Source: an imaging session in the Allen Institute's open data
# A motor cortex neuron that earned water by moving with the crowd

A mouse was given control of a water spout through a single neuron in its motor cortex. In principle it could have learned to drive that cell alone, on cue. In this session it showed little sign of either. The chosen neuron turned out to be the most gregarious of the 40 cells recorded. About three times a minute it burst together with many of its neighbours, and the mouse usually moved when it did. These shared bursts earned the water.

The signal that began each trial did reach this patch of cortex, quickly and reliably. But it mainly excited other neurons, a set that also answers the spout's steps and flickers together while the mouse sits still. These cells were active as bursts began, too, yet the start of a trial only occasionally led to a burst. Between bursts the circuit did a third thing: a few cells switched on for up to a minute, in slowly changing combinations.

## The circuit and the task

The cells lay 125 µm below the surface of primary motor cortex, at the top of layer 2/3, in a field about 450 µm wide. Pyramidal neurons in this layer combine input from sensory cortex and thalamus. They excite one another, local inhibitory cells, and the deeper neurons that send commands towards the brainstem and spinal cord.

The mouse was a five-month-old female whose neurons made the red calcium indicator jRGECO1a (the line is described in PLoS One, 2018, PMC6181368). She had also received a virus to put a green indicator in the noradrenaline axons of the locus coeruleus. The records do not say which colour the 40 signals came from, and the listed laser wavelength suits the green one. But their variety, including opposite responses to the same event, fits cortical cell bodies, and they are treated as such here. Activity is given as percentage change from each cell's baseline brightness, sampled 19 times a second, and includes some stray light from surrounding fibres.

Each trial began with a tone. Whenever the "conditioned" neuron brightened past a threshold, a motor stepped the spout towards the head-fixed mouse, about a quarter of a second later. Nine steps, or 6 mm, within ten seconds brought it into position, and a lick then released water. After 20 trials the experimenter lowered the threshold from about 97% to 47% above baseline. The main block of 131 trials followed, lasting 23 minutes. Numbers refer to that block unless stated.

In other mice doing this task, success typically rises over tens of trials and the conditioned neuron gains more activity than the cells around it, although sessions vary widely (bioRxiv preprint, 2026, PMC12991118). That study deliberately chose conditioned neurons that were active but weakly tuned to trial start. This one may have been picked the same way.

## The conditioned neuron bursts with its neighbours

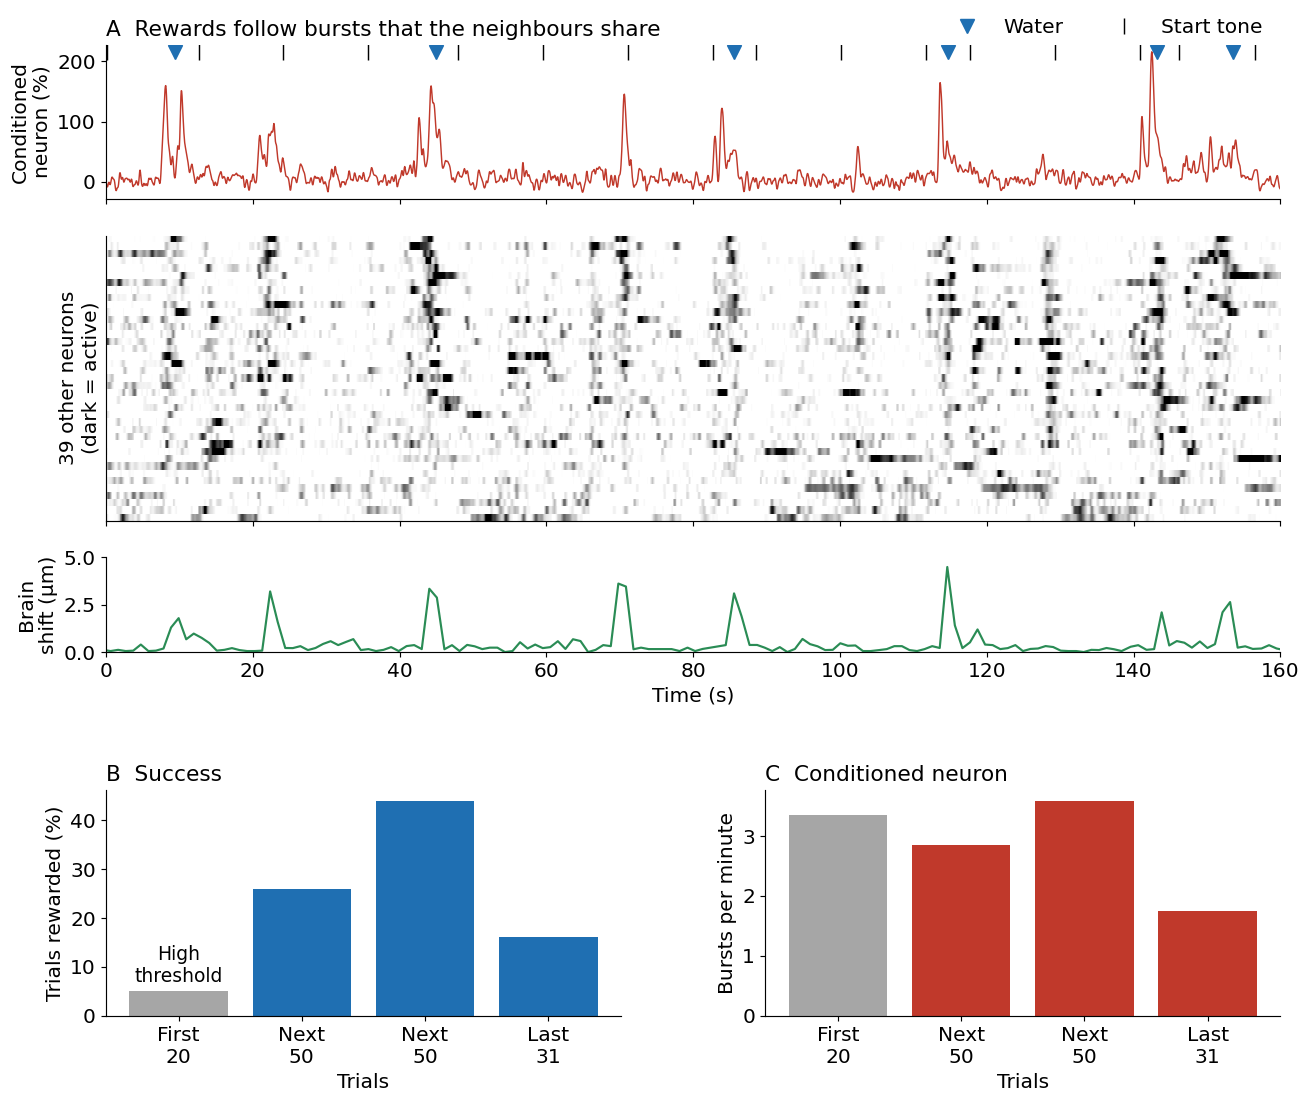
The conditioned neuron was near baseline most of the time. It produced 65 bursts, meaning episodes that rose more than 50% above baseline. The median burst lasted 2.4 s and peaked at 112%. Bursts filled 13% of the time but accounted for 84% of the motor's step commands. Every rewarded trial contained one, as the threshold all but required. A winning burst typically brought the spout into position in 1.9 s.

The neighbours joined in (panel A above). In the first second of a burst, 31 of the 39 other cells brightened more than at randomly shifted times, and 14 rose by over 15%. The small rises may be stray light, since five nearly silent cells rose by 6% and only about 15 cells clearly exceeded them. That background cannot explain the two closest partners, which rose by 40% and 35%, against 54% for the conditioned neuron. No two signals shared enough frame-to-frame noise to be the same cell.

The conditioned neuron followed the summed activity of the others more closely than any other cell did, with a correlation of 0.61 against a median of 0.36. Its neighbours predicted 51% of its variance in held-out stretches of the recording. The coupling was there from the start. It already ranked second of 40 in the opening 20 trials, when the mouse had earned only one reward. Its relation to the others in those trials still predicted its activity in each third of the main block, with correlations of 0.68, 0.68 and 0.62.

The neighbours were not simply reacting to the approaching spout. In 25 bursts with no step in the preceding two seconds, they were already 7% above their earlier level as the burst began. The likely mechanism is a shared drive to many cells, perhaps amplified by their excitatory connections.

## The burst accompanies a movement

No video was available, but small shifts of the brain under the microscope betray movements of the body. Of 50 bouts in which the brain shifted by more than 1.5 µm, 47 came with a burst of the conditioned neuron. Chance would give 28%. Conversely, 83% of bursts came with a shift of more than 1 µm, against 27% by chance. When activity was aligned to these movements, the conditioned neuron was only the third strongest responder. It behaved as one member of a movement ensemble.

Moving tissue can fake a calcium signal, but these shifts seem too small and too late to double a cell's brightness. As a burst began, the average shift, sampled once a second, was only 0.5 µm. It reached its peak of 1.6 µm one to two seconds later. Simultaneous shifts explained 18% of the conditioned neuron's variance, much less than its neighbours did. The image did match its reference less well from the start of a burst, so some early distortion cannot be excluded.

Licking was often part of the movement. About four in five movement bouts included licks, and the brain shifted most around the first one. That lick came 1.5–2 s after burst onset, but the delay may only reflect the spout's travel. Licks registered only on contact, 99% of them after at least six of the nine steps. In the 17 bursts without a detected lick, the spout never came that close. The conditioned neuron did not simply follow the tongue, however, because it was back near baseline within 2 s of the water, while the mouse was still licking.

The simplest reading is that the burst belongs to the start of a movement, perhaps a shift of posture or a reach with the tongue, and that the interface rewarded that movement indirectly. Which movement it was, and whether the mouse meant it, is unknown. Arousal may contribute, because noradrenaline and acetylcholine axons across the cortex become active with whisking and locomotion (eLife, 2023, PMC10238096).

## Success rose and fell without a stronger neuron

The mouse won 1 of 20 trials at the high threshold and 40 of 131 at the low one (panel B above). The jump came from the experimenter: at the low threshold, the activity in the opening trials would have won about 9 of the 20. The conditioned neuron burst 3.4 times a minute before the change and 2.8 times a minute after it, with similar median peaks of 105% and 112%.

Within the main block, success went from 26% in the first 50 trials to 44% in the next 50, then fell to 16% in the last 31. There was no overall trend (p = 0.9), and successful trials did not get faster. The first 100 trials alone do show a rise (p = 0.02), so a spell of learning is possible, but that cut-off was chosen after seeing the data.

What tracked success was how often the whole event occurred. Across the same three stretches, bursts came 2.8, 3.6 and 1.7 times a minute (panel C), and movement bouts 1.9, 3.0 and 1.6 times a minute. Bursts did not grow, and the conditioned neuron did not gain on its neighbours. Its average activity during a movement tended to fall, from 54% to 46% to 31% above baseline. Its baseline brightness held within about 3%, which argues against the cell fading or drifting out of focus.

Effort or motivation may have risen and then waned, through fatigue or satiety. One guess at why nothing more selective emerged is that the reward could not single this cell out. A neuron that usually fires with a dozen others shares the credit with all of them, and with the movement.

## The start of a trial evokes the resting pattern

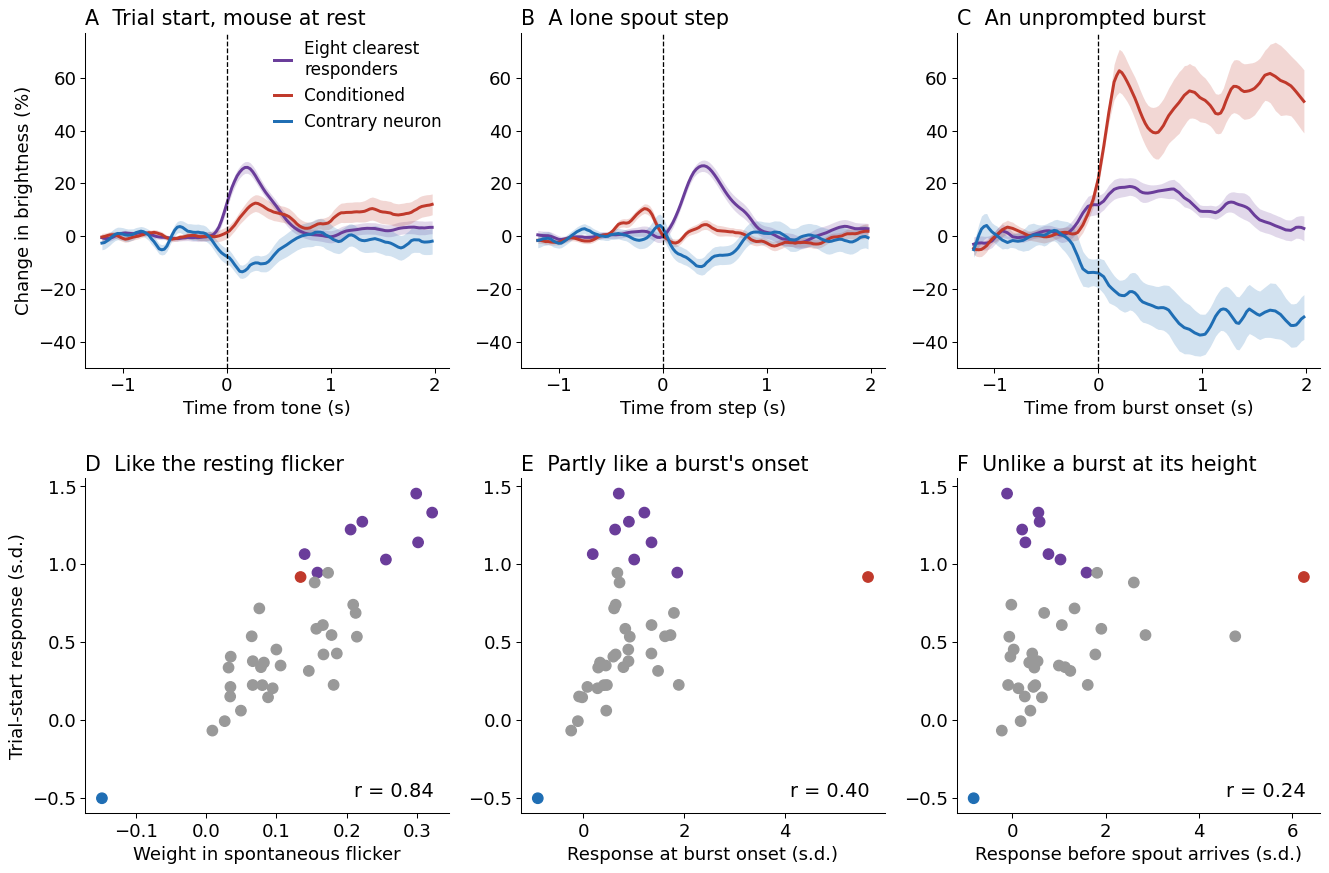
On 69 trials that began with the mouse at rest, 23 of the 40 cells brightened significantly within 0.4 s of the tone. The eight clearest responders rose by 23% on average, against 3% in the nearly silent cells. The group rose on 64 of the 69 trials and did not habituate. The brain barely moved, by 0.26 µm compared with 0.21 µm beforehand.

More than one event could trigger this response. When the spout had not moved in the previous trial, the response reached half height 0.10 s after the tone and peaked at 0.23 s. When the spout had to retract, which it began doing 0.18 s before the tone, the response came about 0.1 s earlier. That is why the average in panel A starts before zero. In either case it stayed above half height for about 0.4 s. A lone forward step of the spout was just as effective (panel B). Over 61 such steps outside bursts, the eight cells rose by 23%, and the pattern across all cells matched that at trial start (correlation 0.81). The cells seem to signal that something sudden has happened.

The same cells also flickered together with no stimulus. In almost ten minutes of rest, away from tones and spout steps, the strongest shared fluctuation carried 8% of the fast variance, against 3% for shuffled signals. A cell's weight in this flicker predicted its response at trial start, with a correlation of 0.84 across cells (panel D). Spontaneous events as large as the median evoked one occurred several times a minute, about as often as trials began.

The trial-start cells also took part in the opening of a burst. In 17 unprompted bursts, with no tone or step just before them, the eight cells rose by 17% in the first 0.4 s (panel C), and the two patterns correlated at 0.40 (panel E). They then faded while the conditioned neuron stayed high. In the second before the spout arrived they were up by only 9%, against its 55%, and the correlation was 0.24 (panel F).

The conditioned neuron's median response at trial start was only 2%, although occasional bursts lifted its mean to 7%. Over both blocks, bursts began about three times as readily in the 0.8 s around trial start as at other times, 10.8 against 3.2 per minute. But this added only about ten bursts to a total of 76, and only 5 of the 36 bursts that brought the spout home began then. The size of the trial-start response did not predict success (p = 0.46).

An external event thus seems to set off a pattern that the circuit already produces. Local wiring could favour that pattern, or it could reflect a small movement that occurs both spontaneously and after sounds. Tones are known to elicit whisker movements nearly identical to spontaneous ones (Journal of Neuroscience, 2026, PMC13326863), and such a twitch might not shift the brain.

## The busiest cells fall quiet during licking

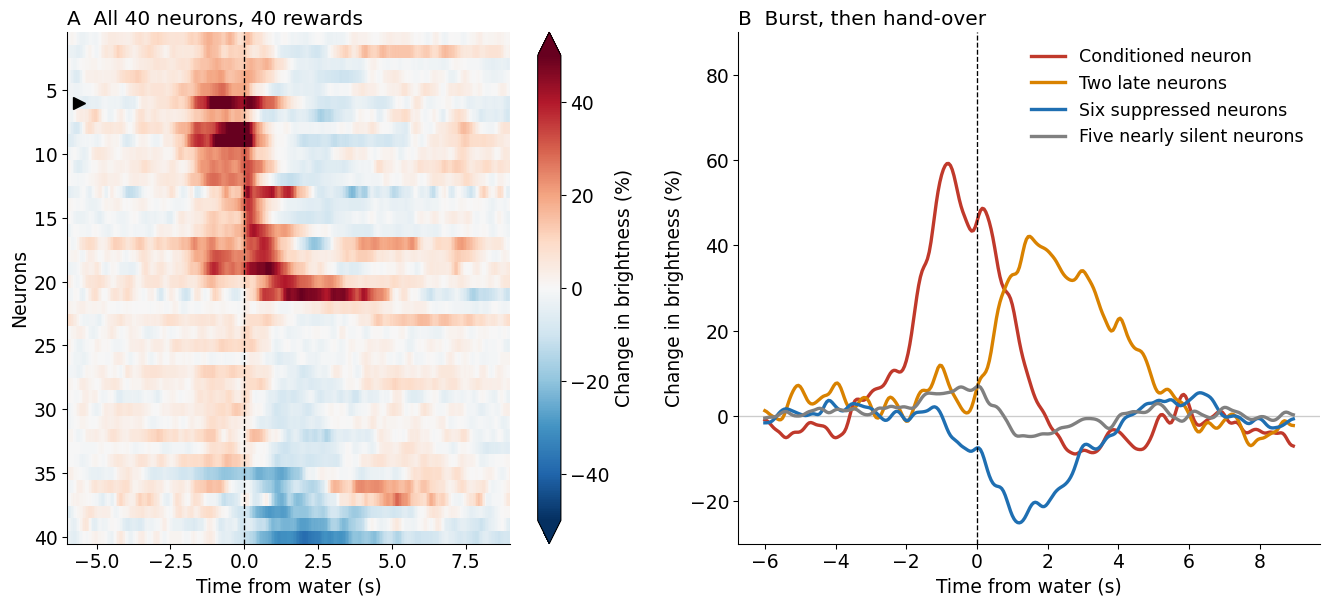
Activity was unevenly shared. The median cell produced 4.5 clear calcium events a minute, each about 0.6 s wide. Rates ranged from 0.3 to 19 a minute, and the five busiest cells supplied 36% of all events. These figures describe hand-picked cells and miss small events.

Around each reward, activity passed from one set of cells to another. The conditioned neuron (arrowhead in panel A) peaked 0.8 s before the water. Several cells peaked at the rewarded lick, and two peaked 1.4 and 1.9 s after it. The order of the 17 most strongly activated cells was repeatable between alternate rewards (rank correlation about 0.8).

From 1 to 2.5 s after the water, with the mouse licking about five times a second, 6 cells were significantly above their earlier level and 16 were below it. Ten of those decreases were small, and could be background, since the nearly silent cells dimmed by 4%. The other six cells fell by 15–34% and as a group recovered by about four seconds. They included four of the five busiest cells, although suppression is naturally easiest to see in a busy cell.

Water was not needed. In ten bouts of unrewarded licking from both blocks, the same six cells fell by 23%, compared with 21% after reward. The cells most excited during drinking also rose without water, though less, by 14% against 25%. Suppression therefore goes with licking or the state that accompanies it. Local inhibition is a plausible cause. In whisker motor cortex, layer 2/3 neurons hyperpolarise when whisking starts and most remain suppressed while it continues (Neuron, 2016, PMC5196025).

## One neuron runs against the rest

Most pairs of cells were weakly and positively correlated, with a median of 0.10. One busy neuron (blue in the trial-start figure) was negatively correlated with 33 of the other 39, with a median of −0.12. It dimmed by 16% when bursts began, and by more in unprompted ones. It was the only cell to dim significantly at trial start, by 10%. It also fell during the spontaneous flickers and during licking.

Its opposition held during rest alone (34 of 39 cells) and in the separate opening block (31 of 39). Stray background light would push these correlations upwards, and a movement artefact should fade when the brain is still. This neuron may receive inhibition that grows with local activity, whichever group supplies that activity. Its cell type is unknown.

## A few cells stay on for tens of seconds

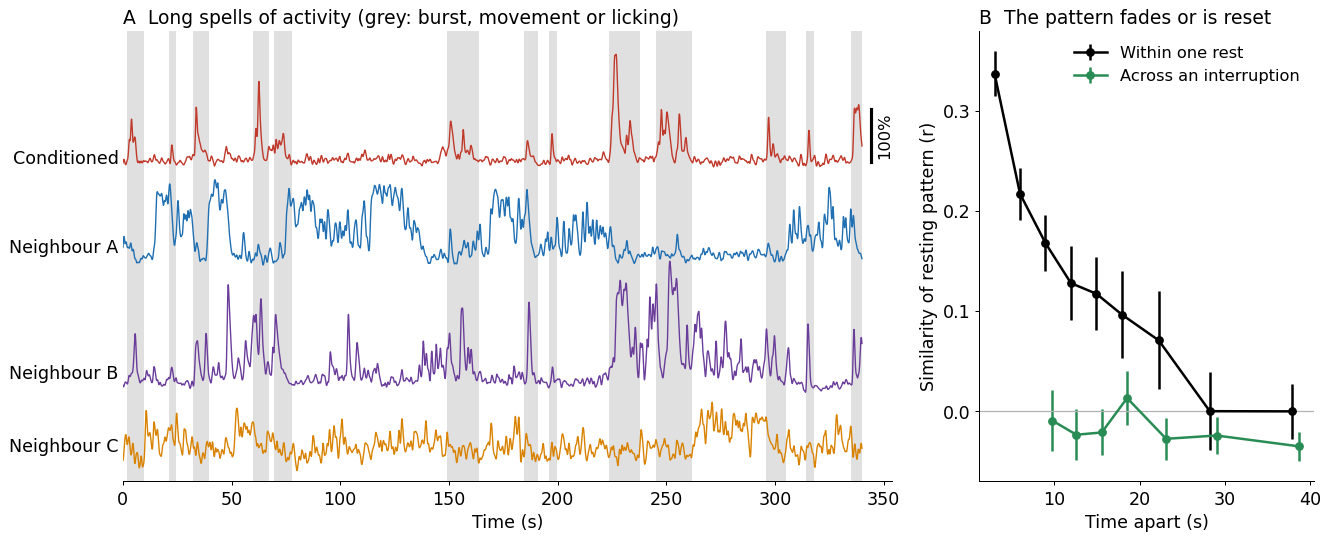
Rest, meaning time free of bursts, detected movement and licking, made up 65% of the block. One neuron (neighbour A) had 15 spells of raised activity longer than 15 s, the longest lasting 63 s. Its average level ranged from 1% above baseline in one rest to 98% in another. Neighbour B had ten such spells, and tended to be on when A was off (correlation −0.33 during rest). Its longest, 75 s, spanned bursts as well as rest.

These spells looked like firing, because the signals fluctuated more as they rose. Brain position explained less than a tenth of the slow variation in either cell.

The population as a whole kept a fading trace of its resting pattern (panel B). Two moments in the same rest had a similarity, or correlation across cells, of 0.34 when 3 s apart. This fell to 0.12 at 11–20 s and to zero by about 30 s. If a burst, movement or licking bout intervened, similarity at 11–20 s was already gone, at −0.01.

This apparent reset is the most tentative finding. It held in 17 of 23 rests (p = 0.03) and survived allowance for brain position and time since moving. It was not significant when activity was measured only by the size of fast fluctuations, and cells also switched in the middle of a rest. The pattern just before a trial did not reliably predict success, ranking a win above a loss 57% of the time (p = 0.12).

One guess is that these cells reflect posture. Each movement would leave the limbs in a new position, with different cells receiving sustained feedback. Slow changes in arousal, or self-sustaining local activity, could produce something similar.

## What this session adds

These results come from 40 selected cells in one mouse on one day, at an unrecorded stage of training. Cell positions were unavailable, so it is unknown whether the groups were clustered or intermingled.

Within those limits, the session shows what a single-neuron interface can look like when selective learning does not take hold. Overlapping sets of cells produced a brief response to sudden events, a broad movement burst, a licking pattern and slowly changing resting states. The spout was tied to a core member of the movement burst, and water came when that burst was long enough and fell within a trial. Work in other mice suggests that learning this task reroutes preparatory activity, present before the tone, towards the cells that drive the conditioned neuron (PMC12991118). Here the conditioned neuron stayed with its crowd throughout.

